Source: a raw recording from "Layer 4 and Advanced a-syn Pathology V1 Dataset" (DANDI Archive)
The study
Alpha-synuclein preformed fibrils, which seed Lewy-like aggregates, were injected into mouse primary visual cortex (V1). Neuronal calcium was then imaged there in living mice, in layer 4 at 3-6 months after injection and, in another mouse line, at a later stage. The files do not say which mice, if any, were controls.

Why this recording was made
It is one of many runs, not chosen for its content. A live Scnn1a-Cre:GCaMP8s mouse was imaged by two-photon microscopy in V1 at 6 months. GCaMP8s, mainly in layer 4 excitatory neurons, brightens when they fire; it does not label aggregates. Left: fluorescence, fixed contrast. Right: same field, dF/F above each pixel's 30th percentile in this clip, 0% black to +112% white; fine speckle is noise and embossed edges are motion. The run is labelled DG, read as drifting gratings; stimulus times are not stored. The clip covers 59.6 s of a longer run (raw frames 105-704 of 1500, 10 Hz), four averaged per frame (0.4 s), so faster events are blurred. Frames were rigidly aligned and smoothed; bleaching was not corrected. Spatial scale is not recorded; orientation may be rotated or mirrored.

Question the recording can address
Which cells change in brightness during the run, when, and how are these changes arranged in time and across the field?

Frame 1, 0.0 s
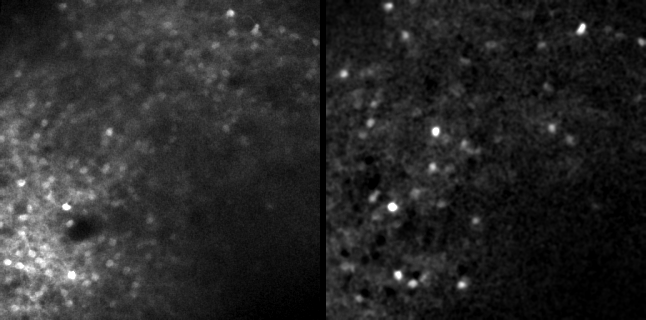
Layer 4 excitatory neurons of V1 are firing sparsely as the clip opens. About a dozen cell bodies stand clearly above their own baselines in dF/F, a few strongly, including one beside a dark gap that is probably a blood vessel, which contains no indicator. These active cells are scattered, and most neighbours stay near baseline. Several somata, seen as dark round spots in dF/F, sit below their 30th percentile, so they are probably quieter now than at other times in the clip.

Layer 4 normally receives visual input from the thalamus, amplifies it through local recurrent excitation, holds it in check with inhibition, and passes it on mainly to layer 2/3. In mouse V1, neurons preferring different orientations are largely intermingled, so a grating could produce this scattered pattern, but so could spontaneous firing; without stimulus times the two cannot be separated. Spikes admit calcium, which GCaMP8s reports with a decay that outlasts the spikes, so some bright cells may have fired just before this frame.

The dense glow in one region reflects indicator expression, focal depth and optical access as well as activity. The study asks whether synuclein pathology alters such firing; aggregates are unlabelled, and this mouse's treatment is unstated.

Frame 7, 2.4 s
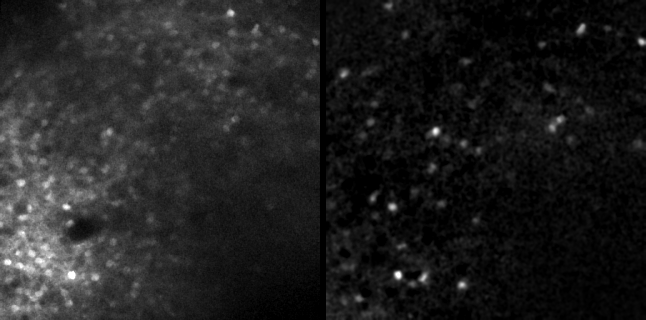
Most of the neurons active at the start are now firing less, while a few others take over, so the active set is turning over cell by cell. The neuron beside the probable vessel fades step by step across the 2.4 s, and the strong cell near the upper edge holds until about 2.0 s before dropping. GCaMP8s usually decays within about a second after brief firing, so the slower fade probably reflects spiking that tapers off rather than one burst ending.

In the right half of the field, a cell touching an already active neighbour comes on between 1.6 and 2.0 s and stays bright. Another at the far upper edge also strengthens, while the bright neuron below the vessel shows no clear loss, though it is at the top of the display range. Nothing spreads outward from these cells, which argues against a travelling wave.

The diffuse signal between somata rises and falls, and is lowest at 2.4 s, about 8% down from 1.6 s. It comes from neurites and out-of-focus cells, so shared input may have weakened. Quiet somata keep their contrast to within about 4%, which fits this better than a focal shift, although the dip is too small to settle it.

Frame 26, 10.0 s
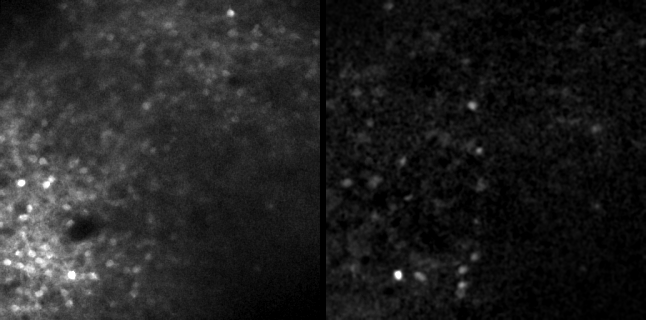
The active set of layer 4 neurons turns over again, then thins to a few persistent cells. By 3.6 s a neuron far to the side of the vessel has come on, and a neighbour has joined the strong cell in mid-field. At 4.0 s about seven separated neurons above them rise within the same 0.4 s, as diffuse signal brightens in that part of the field. So many onsets at once are unlikely by chance and suggest shared thalamic or recurrent input, possibly a grating. At 6.4 s a neuron comes on abruptly beside an active cell to the side of the vessel, forming a stacked pair that persists.

The mid-field pair takes about 5 s to fade and one of the later cells is still bright at 10.0 s, longer than GCaMP8s decay alone would explain, so these cells probably kept spiking. The neuron below the vessel stays strong but not constant: it roughly halves by 7.6 s and recovers by 9.6 s. Whether such long firing is abnormal cannot be judged here.

Diffuse signal collapses across the field at 7.2-8.8 s and is back by 9.2 s. Around quiet somata it falls by nearly a fifth, yet those somata lose only about 6% of their contrast. Dimmer illumination would reduce both alike and defocus would blur the cells, so a shared drop in neurite and out-of-focus activity is the likeliest cause, and the dip of the persistent cell fits it.

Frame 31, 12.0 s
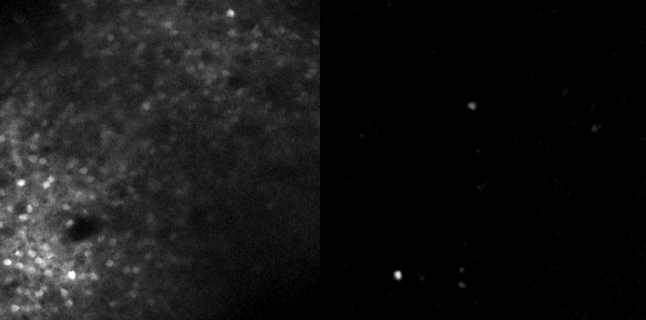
The active set of layer 4 neurons keeps shrinking with no clear replacements, so by 12.0 s two cells dominate: the neuron below the vessel and one in the upper middle of the field. The upper-middle cell first strengthens, peaking near 11 s, so it resumed spiking while others stopped. The small group above the vessel holds until 10.8 s, is about half as bright at 11.2 s and is gone by 11.6 s. Diffuse signal is flat between 10.8 and 11.2 s as these cells fade, so their loss is not just the background dropping; they probably stopped firing and their calcium cleared. The stacked cells to the side of the vessel fade more gradually, as if their spiking tapered off.

At 12.0 s almost the whole field sits below baseline and both persistent cells dim. Quiet somata keep their contrast while the signal around them drops, which argues against a focus or illumination shift and for a shared fall in input; cells below baseline appear black even if weakly active. A similar deep low came near 8 s and a shallower one near 2.4 s. These could reflect pauses between gratings, but spontaneous swings in network activity would look the same without stimulus times.

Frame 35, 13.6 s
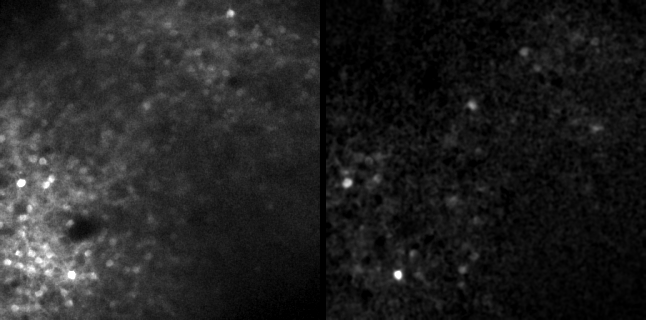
The quiet spell ends between 12.8 and 13.2 s, when diffuse signal rises across much of the field and a few layer 4 neurons join the active set. A neuron above the vessel, toward the edge of the field, appears at 13.2 s and is much brighter at 13.6 s, when dimmer neighbours also emerge. Because this cell keeps climbing well beyond its surroundings, it is probably spiking over both frames, with calcium building up. A weaker cell in the upper part of the field comes on at 13.2 s too, so the onsets are separated rather than spreading from one point.

The neuron below the vessel, which had dimmed, brightens by about half at 13.2 s, and the upper-middle cell recovers with the background. Returning thalamic or recurrent input could drive both neurites and these few somata. The contrast of quiet somata changes by only about 6% while the signal around them rises by about a quarter, so more laser light or better focus does not explain the field-wide step. A grating onset is possible but cannot be confirmed.

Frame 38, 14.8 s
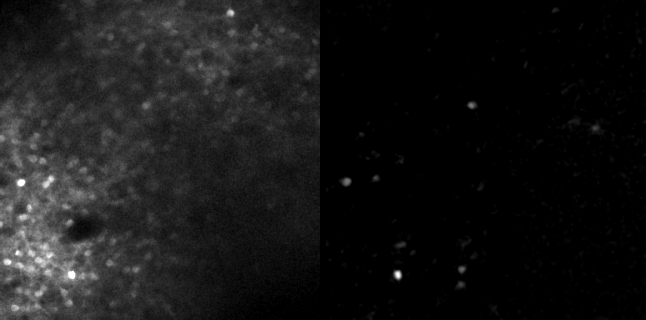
The brief recovery of layer 4 activity ends, leaving a small set of neurons still above baseline. The upper cell that joined at 13.2 s is lost in the background by 14.0 s, as expected after brief firing, whereas the neuron above the vessel holds until 14.0 s and then falls to about a third by 14.8 s, so its spiking probably stopped as calcium was cleared. The stacked pair to the side of the vessel instead strengthens by 14.0 s and still stands out at 14.8 s, which suggests renewed firing in those two cells. The neuron below the vessel remains strongest.

Diffuse signal peaks near 14.0 s, slips at 14.4 s, then drops below baseline almost everywhere by 14.8 s. The drop is abrupt and uniform, reaching even sparsely labelled areas, but quiet somata lose only about 6% of their contrast as their surroundings lose about 17%. Lost input shared across the field therefore explains it better than a change in focus or illumination. This low point comes only about 3 s after the last, and the uneven spacing gives no sign of regular pauses between gratings.

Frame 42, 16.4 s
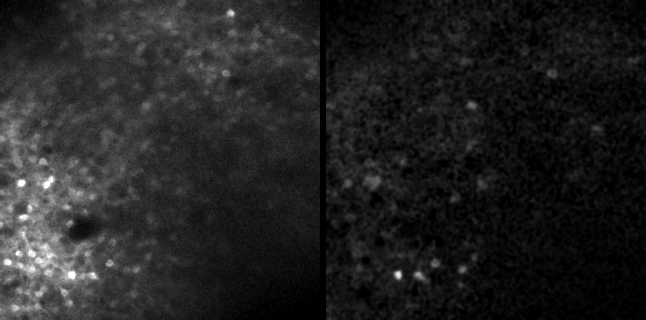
Layer 4 activity first sinks further, then returns with a partly different set of neurons. Through 15.6 s only a few cells stay clearly above baseline, and even the persistent neurons below the vessel and in the upper middle of the field dim. Diffuse signal begins to recover at 16.0 s and jumps at 16.4 s, when at least two neurons join close to the persistent cell below the vessel, a paired group above the vessel brightens, and a distant upper cell appears as a ring, as expected when GCaMP8s is largely excluded from the nucleus.

The change is not uniform: the neuron above the vessel, active since 13.2 s, keeps fading relative to its surroundings as its neighbours rise, and a few somata near the vessel remain below baseline. Renewed thalamic or recurrent input probably recruited a subset of cells. The same quiet somata and processes are visible before and after the jump, with nearly unchanged contrast, so a move of the focal plane is an unlikely cause of these onsets.

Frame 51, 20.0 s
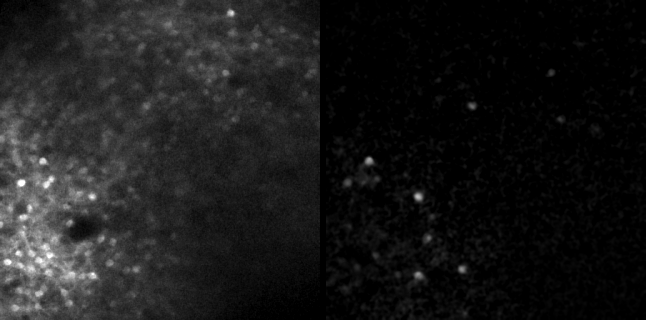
The longest-active layer 4 neuron in view, just below the vessel, finally goes quiet: it is still clear at 17.6 s, fades steadily from then on and is lost by about 20.0 s. Its close neighbour remains visible, so this is a cell-specific loss, probably spiking that tapers off, followed by calcium clearance.

Activity meanwhile shifts between regions. Two separated neurons in the upper part of the field, far from the vessel, peak near 18.0-18.4 s and fade over the next second or so. Then, at 19.2 s, four neurons around the vessel brighten within one 0.4 s step: one well above it that had begun to rise at 18.8 s, one just above it, one on its upper margin and one at its edge. The upper-margin cell fades within about a second, but the other three outlast the background drop at 20.0 s, which supports real firing.

Diffuse signal at 19.2 s rises around the vessel while falling elsewhere, and the vessel itself stays dark. Local neurites therefore probably share the drive that recruits these cells; a uniform illumination change cannot explain opposite changes. The sequence suggests different inputs recruiting different subsets, not a spreading wave.

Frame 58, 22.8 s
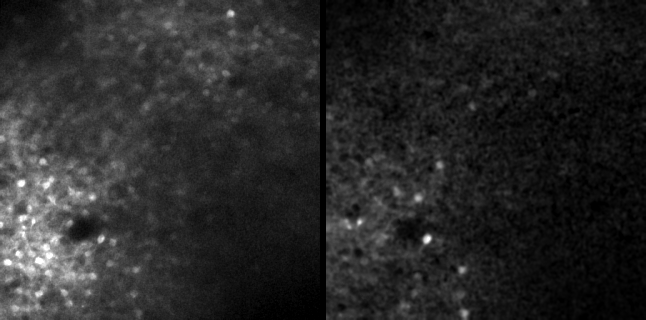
Layer 4 activity passes through another low point and then returns with a changed active set. At 20.4-20.8 s diffuse signal is almost absent, yet several neurons near the vessel stay above baseline. One at the vessel's edge is steady until 20.8 s, is clearly brighter by 21.6 s and is strongest at 22.8 s, so it probably resumed or increased spiking. The group farther above the vessel fades over the same interval, as does the remaining cell below it, even as the background rises, which fits firing that stopped and calcium being cleared; the cell just above the vessel dips but stays active. A different cell above the vessel emerges at 22.0 s and persists, and two small bright spots on the vessel's other side sharpen at 22.8 s.

At 22.8 s the diffuse rise is strongest around the vessel, but the vessel and several somata stay dark. Uniform brightening would have lifted these too, and quiet somata keep their contrast, so renewed neurite activity, probably from shared input, is the best reading.

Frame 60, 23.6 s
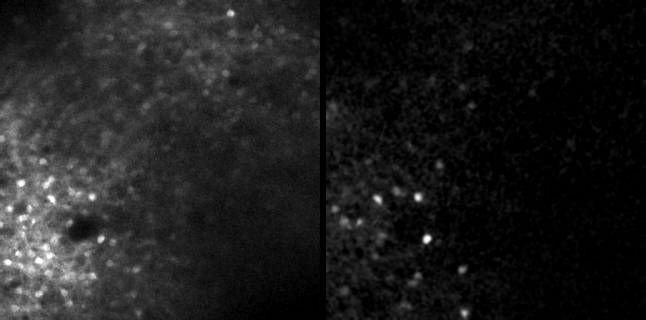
Two layer 4 neurons above the vessel join the strongly active set almost together. Between 22.8 and 23.2 s, one that was already weakly active brightens sharply, and an elongated cell farther along appears from near baseline. Both also brighten in raw fluorescence and stay strong at 23.6 s as diffuse signal falls, so they probably fired a burst within the same 0.4 s. Slight tissue motion is visible at 23.2 s, but it would not easily produce rises that last through the next frame. Quieter cells lie between them, which fits shared thalamic or recurrent input recruiting selected cells, though two onsets could coincide by chance.

The neuron at the vessel's edge remains strongest, so its spiking probably continues. The two small spots across the vessel weaken by 23.2 s without vanishing.

By 23.6 s diffuse signal has dropped by about a tenth around quiet somata, whose own contrast does not change, leaving a faint residue mainly around the vessel. Neurite activity therefore probably waned while these two somata stayed active; loss of light or focus would have dimmed the quiet somata too.

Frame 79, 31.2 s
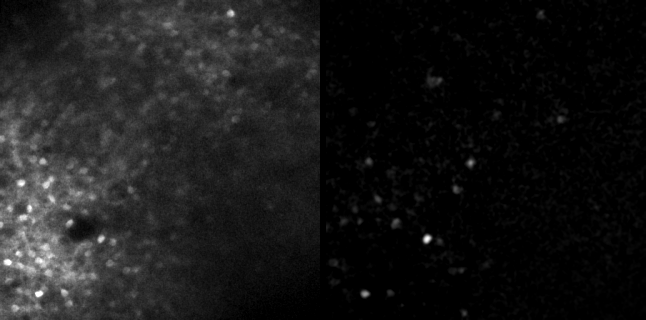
The two layer 4 neurons that came on together above the vessel now diverge. The rounder one has lost most of its signal by 26.0 s, whereas the elongated one fades more gradually and remains faintly visible at 31.2 s. Any shared drive was therefore probably brief, with later spiking differing between the cells.

Other neurons take over in a staggered sequence. The one farther above the vessel, active earlier, brightens again at 24.8 s, peaks near 27.2 s and then declines over several seconds, while one of the small sources across the vessel flares again at 26.8-27.2 s and is nearly gone by 28.8 s, as expected after a short burst. A neuron well below the vessel first appears at 25.6 s, sags, then builds from about 28.4 s to a peak at 30.4 s. Two mid-field cells and a distant elongated source peak at 30.0-30.4 s, then dim. The vessel-edge neuron stays strongest throughout, so it probably keeps spiking.

Diffuse signal flickers up and down, is raised mainly in the upper field at 27.2 s and is very low by 31.2 s. A uniform illumination change cannot explain the patchy rise, and quiet somata largely keep their contrast at the final low, so changing neurite activity is the likeliest source.

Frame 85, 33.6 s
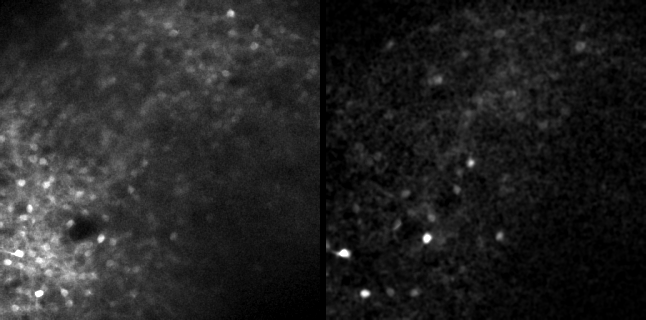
Several layer 4 neurons start firing one after another, ending with an abrupt strong burst. Between the two persistent mid-field cells, a third is faint at 32.4 s, clear at 32.8 s and much weaker by 33.2-33.6 s, as expected after a few spikes and calcium clearance. Its neighbours barely change as it appears, so it was recruited individually. A neuron farther to the side of the vessel builds from 32.8 s to 33.6 s, while the cell well below the vessel strengthens even when diffuse signal is low, so both probably increased their spiking.

Near the field edge, on the vessel's other side, a barely visible neuron jumps to rival the vessel-edge cell at 33.6 s. A thin process brightens with it, probably a dendrite with calcium raised by backpropagating spikes or synaptic input.

Diffuse signal reaches its low at 32.0 s, jumps at 32.4 s, drops by 32.8 s and returns at 33.6 s. These flips of roughly a tenth are fast, but quiet somata keep their contrast to within about 5% through them. Brief, shared bouts of neurite activity fit that better than focus or illumination changes.

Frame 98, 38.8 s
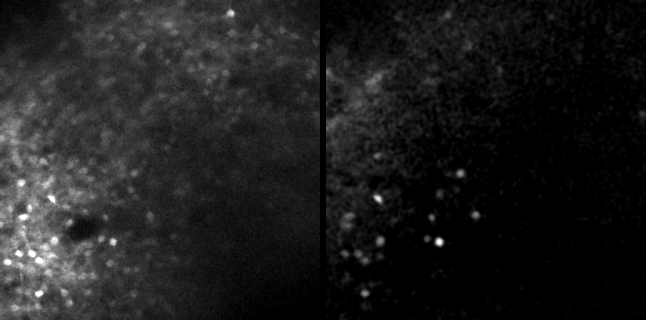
Firing in layer 4 passes between close neighbours while more cells around the vessel join. The long-active vessel-edge neuron declines from about 34.8 s and is weak by 38.8 s, after more than 15 s of strong activity. The cell beside it comes on at 34.0-34.4 s, outshines it by 35.2 s and stays strong, so the two overlap for about 3 s. A mid-field pair makes a similar switch. Both members of each pair are visible at once, so sideways motion cannot explain the handovers; adjacent cells probably received different drive, perhaps because they prefer different stimuli.

Recruitment then proceeds on all sides of the vessel at once. Cells across the vessel and one on its upper margin are strong by 35.6 s, the elongated neuron above by 36.4 s and another farther aside by 37.2 s, with a last cell below flaring at 38.0 s. This mixed order is not a spreading front. The neuron that burst near the field edge stays near its peak for about 3 s, probably by continued spiking, and then fades.

At 38.8 s diffuse signal remains only toward one corner and most recruited cells dim. Quiet somata near the vessel change little, so shared drive there has probably fallen, but the elongated cell and new vessel-side neuron still stand out, so both probably keep firing.

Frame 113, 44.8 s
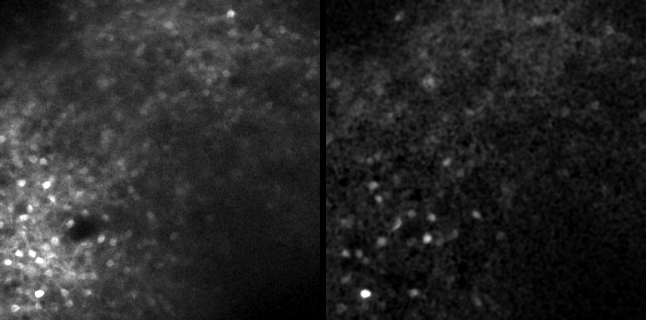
Layer 4 firing thins to a residual set, then returns in different neurons. At 40.0-40.8 s diffuse signal nearly vanishes, while several cells around the vessel stay above baseline. From about 41.2 s other cells join in sequence: one below the vessel flares briefly, one on the vessel's upper margin peaks near 42.8 s, and the neuron well below the vessel brightens strongly by 43.6 s. It is still the brightest at 44.8 s, so it probably fired a sustained burst. At 44.0 s about six other cells around the vessel brighten within the same 0.4 s although diffuse signal is low; most sag again by 44.4 s. So many joint onsets are unlikely by chance and suggest a brief shared input.

Beside the vessel, the earlier handover reverses: the cell that took over fades while the edge neuron regains dominance by 44.0 s. Above the vessel, the elongated cell dims, partly recovers near 42.8 s and weakens again, as a neighbour that was below baseline at 38.8 s comes on by 43.6 s. Opposite changes in neighbours suggest cell-specific input, perhaps different stimulus preferences.

Diffuse signal clusters around the vessel at 44.0 s, then broadens at 44.8 s. Neurite activity is the likeliest source, since the tissue barely shifts; a curved bright edge at the vessel then may be an active process or slight local movement.

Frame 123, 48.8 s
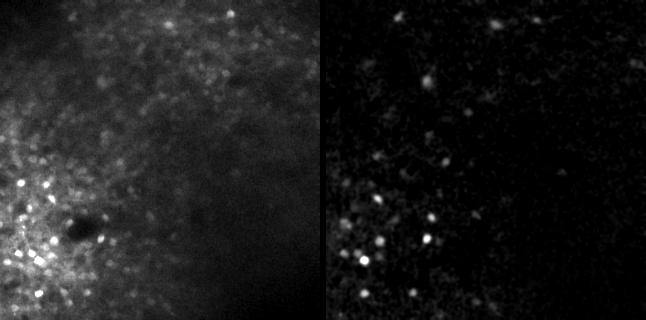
Layer 4 neurons around the vessel are recruited together, then activity passes to other cells, including several far off in the upper field. By 45.6 s the cell on the vessel's upper margin, one farther to its side, one across the vessel and one above it have all brightened, which fits shared input to a selected subset. Their later courses differ: the cell above roughly halves within about a second, the side cell is faint by 48.8 s, and the upper-margin cell remains clear. The vessel-edge neuron strengthens by 46.8 s, as does another below the vessel, while the neuron well below holds until about 47.6 s and then slowly dims, so its burst is probably tapering.

At 47.2 s another joint recruitment follows: several separated upper-field neurons emerge within the same 0.4 s, and the neuron near the field edge bursts again, while an elongated cell above the vessel brightens at 48.0 s. These rises begin before the slight tissue shifts at 47.6-48.0 s, and the upper-field and elongated cells outlast the diffuse signal's drop at 48.8 s, which supports spiking. Fine processes around the vessel at 45.6 s, when the tissue is nearly still, are probably active neurites.

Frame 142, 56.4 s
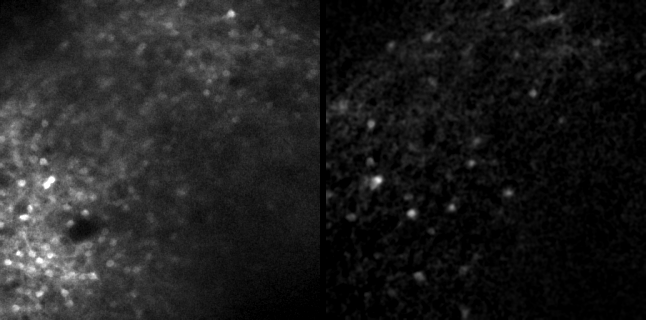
Layer 4 activity moves from the cluster around and below the vessel to a largely different, more dispersed set of neurons. The cluster dims together from about 49.6 s and is nearly lost by 55.2 s. From 51.2 to 52.4 s the whole field sinks below baseline while these same cells stay faintly visible, so that low point exaggerates their loss, but they do not return when diffuse signal recovers; their spiking probably stopped and calcium cleared.

At 53.2 s several separated neurons, from above the vessel to well across the field, come on within the same 0.4 s and stand out by 54.0 s, which fits shared input to another subset, perhaps a changed stimulus. Their fates differ: one above the vessel is nearly lost by 55.2 s, while others persist to 56.4 s.

Near the elongated cell above the vessel, a close pair of somata rises from 53.2 s and is strongest at 56.4 s. The elongated cell was already almost gone by 52.4 s, so this is later recruitment of neighbours rather than a direct handover. A neuron on the vessel's upper margin also builds from 55.2 s, probably through continued firing. Streaky texture at 52.8 s suggests tissue movement, so fine changes then are unreliable.

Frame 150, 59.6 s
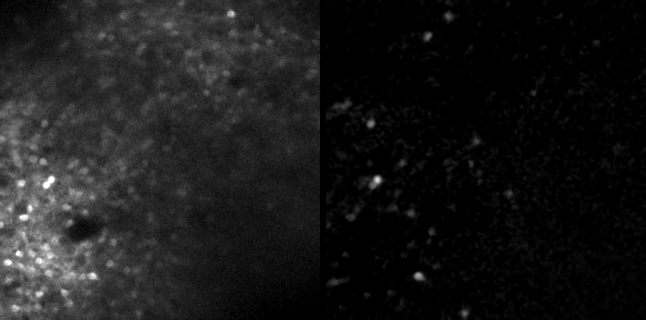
Layer 4 activity thins, then returns in a scattered subset of neurons as the clip ends. A far upper-field cell peaks at 57.6 s and has dimmed by 58.0-58.4 s, as expected after a short burst, and another upper-field neuron, far above the vessel, comes on at 58.4 s. By 59.2 s a neighbour of that cell has appeared, while three neurons that had dimmed strengthen again: the one beside the early persistent cell below the vessel, one above the vessel, and the brighter member of the close pair above the vessel. Streaky texture at 59.2 s reflects slight tissue movement, but all five cells remain visible as diffuse signal collapses at 59.6 s, and the vessel's upper-margin cell fades as they rise. Renewed, cell-specific spiking is therefore likely, perhaps from shared input.

In the close pair, the dimmer member stays roughly steady while the other brightens abruptly, so the two are recruited separately rather than exchanging activity. Without stimulus times or a known control, neither grating responses nor a pathology effect can be identified.

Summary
Layer 4 excitatory neurons receive thalamic input, amplify it through recurrent excitation under inhibitory control, and pass it mainly to layer 2/3. GCaMP8s reports their spiking through calcium. Here, firing was sparse and its membership kept changing. About a dozen scattered neurons were clearly active at 0 s, and few remained by 12.0 s. The neuron below the probable vessel stayed strong, with dips, until about 17.6 s and was lost by 20.0 s. The vessel-edge neuron came on at 19.2 s, dominated from about 21.6 s until it dimmed after 34.8 s, and regained dominance by 44.0 s. Small groups sometimes joined within one 0.4 s frame, notably at 4.0, 19.2, 44.0 and 47.2 s. Activity clustered around the vessel from about 36 to 50 s, with a lull near 40 s, then shifted to a more dispersed set by 54.0 s and remained scattered at 59.6 s. Different inputs probably recruited different subsets. Diffuse signal repeatedly rose and collapsed. At the deep lows it fell by about a fifth around quiet somata, whose own contrast fell only about 5%, so focus or illumination is an unlikely cause and shared neurite activity a likely one. Neuropil in mouse V1 is known to fluctuate coherently over at least 200 micrometres, even independently of the stimulus (PMC5519560).

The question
The movie answers this partly. It clearly shows which somata brighten and roughly when: scattered cells at 0.0 s, few at 13.6 s, the vessel-edge neuron at 22.8 s, a vessel-centred group at 38.8 s, and a largely different, scattered set at 59.6 s. Groups of about six or seven separated cells rise together at 4.0, 44.0 and 47.2 s, more than randomly timed onsets would usually give, and neighbours can change in opposite directions, as at 34.4-38.8 s. No travelling wave is visible. The apparent clustering is uncertain because expression, focus and optical access vary across the field, and the brightest cells exceed the display range. Diffuse lows recur at uneven intervals, and similar ones occur in a spontaneous run from another mouse, so they need not mark pauses between gratings. Grating responses, orientation preference and any synuclein effect cannot be determined without stimulus times, treatment identity and a control.

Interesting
1. Adjacent neurons exchange dominance, as beside the vessel at 34.4-38.8 s, with several seconds of overlap, and back by 44.0 s. They may prefer different stimuli or compete through shared inhibition. The handover is fairly certain, its cause is not. Align traces from the whole run to stimulus times, then silence local interneurons.

2. Some neurons stay bright for 15 s or more, notably the one below the vessel until 17.6 s. Sustained or repeated spiking is likely, since GCaMP8s signals in mouse V1 fell by half in a median of about 0.14 s after a visual stimulus (PMC10060165). Abnormal excitability is speculative: activity lasting over 14 s also occurs in other runs of this dataset, including a spontaneous one, though none is a known control. Targeted electrical recording with imaging could measure spiking; comparing control and fibril-injected mice, with aggregates labelled afterwards, could test a link to pathology.

3. One soma near the field edge, far from the vessel, is bright in raw fluorescence throughout the clip yet barely stands out in dF/F. It may express much indicator, fire very steadily, or have raised resting calcium or poor health. The observation is fairly secure, the cause unknown. Check for nuclear filling at high resolution, image across days, and measure resting calcium with a lifetime or ratiometric indicator.

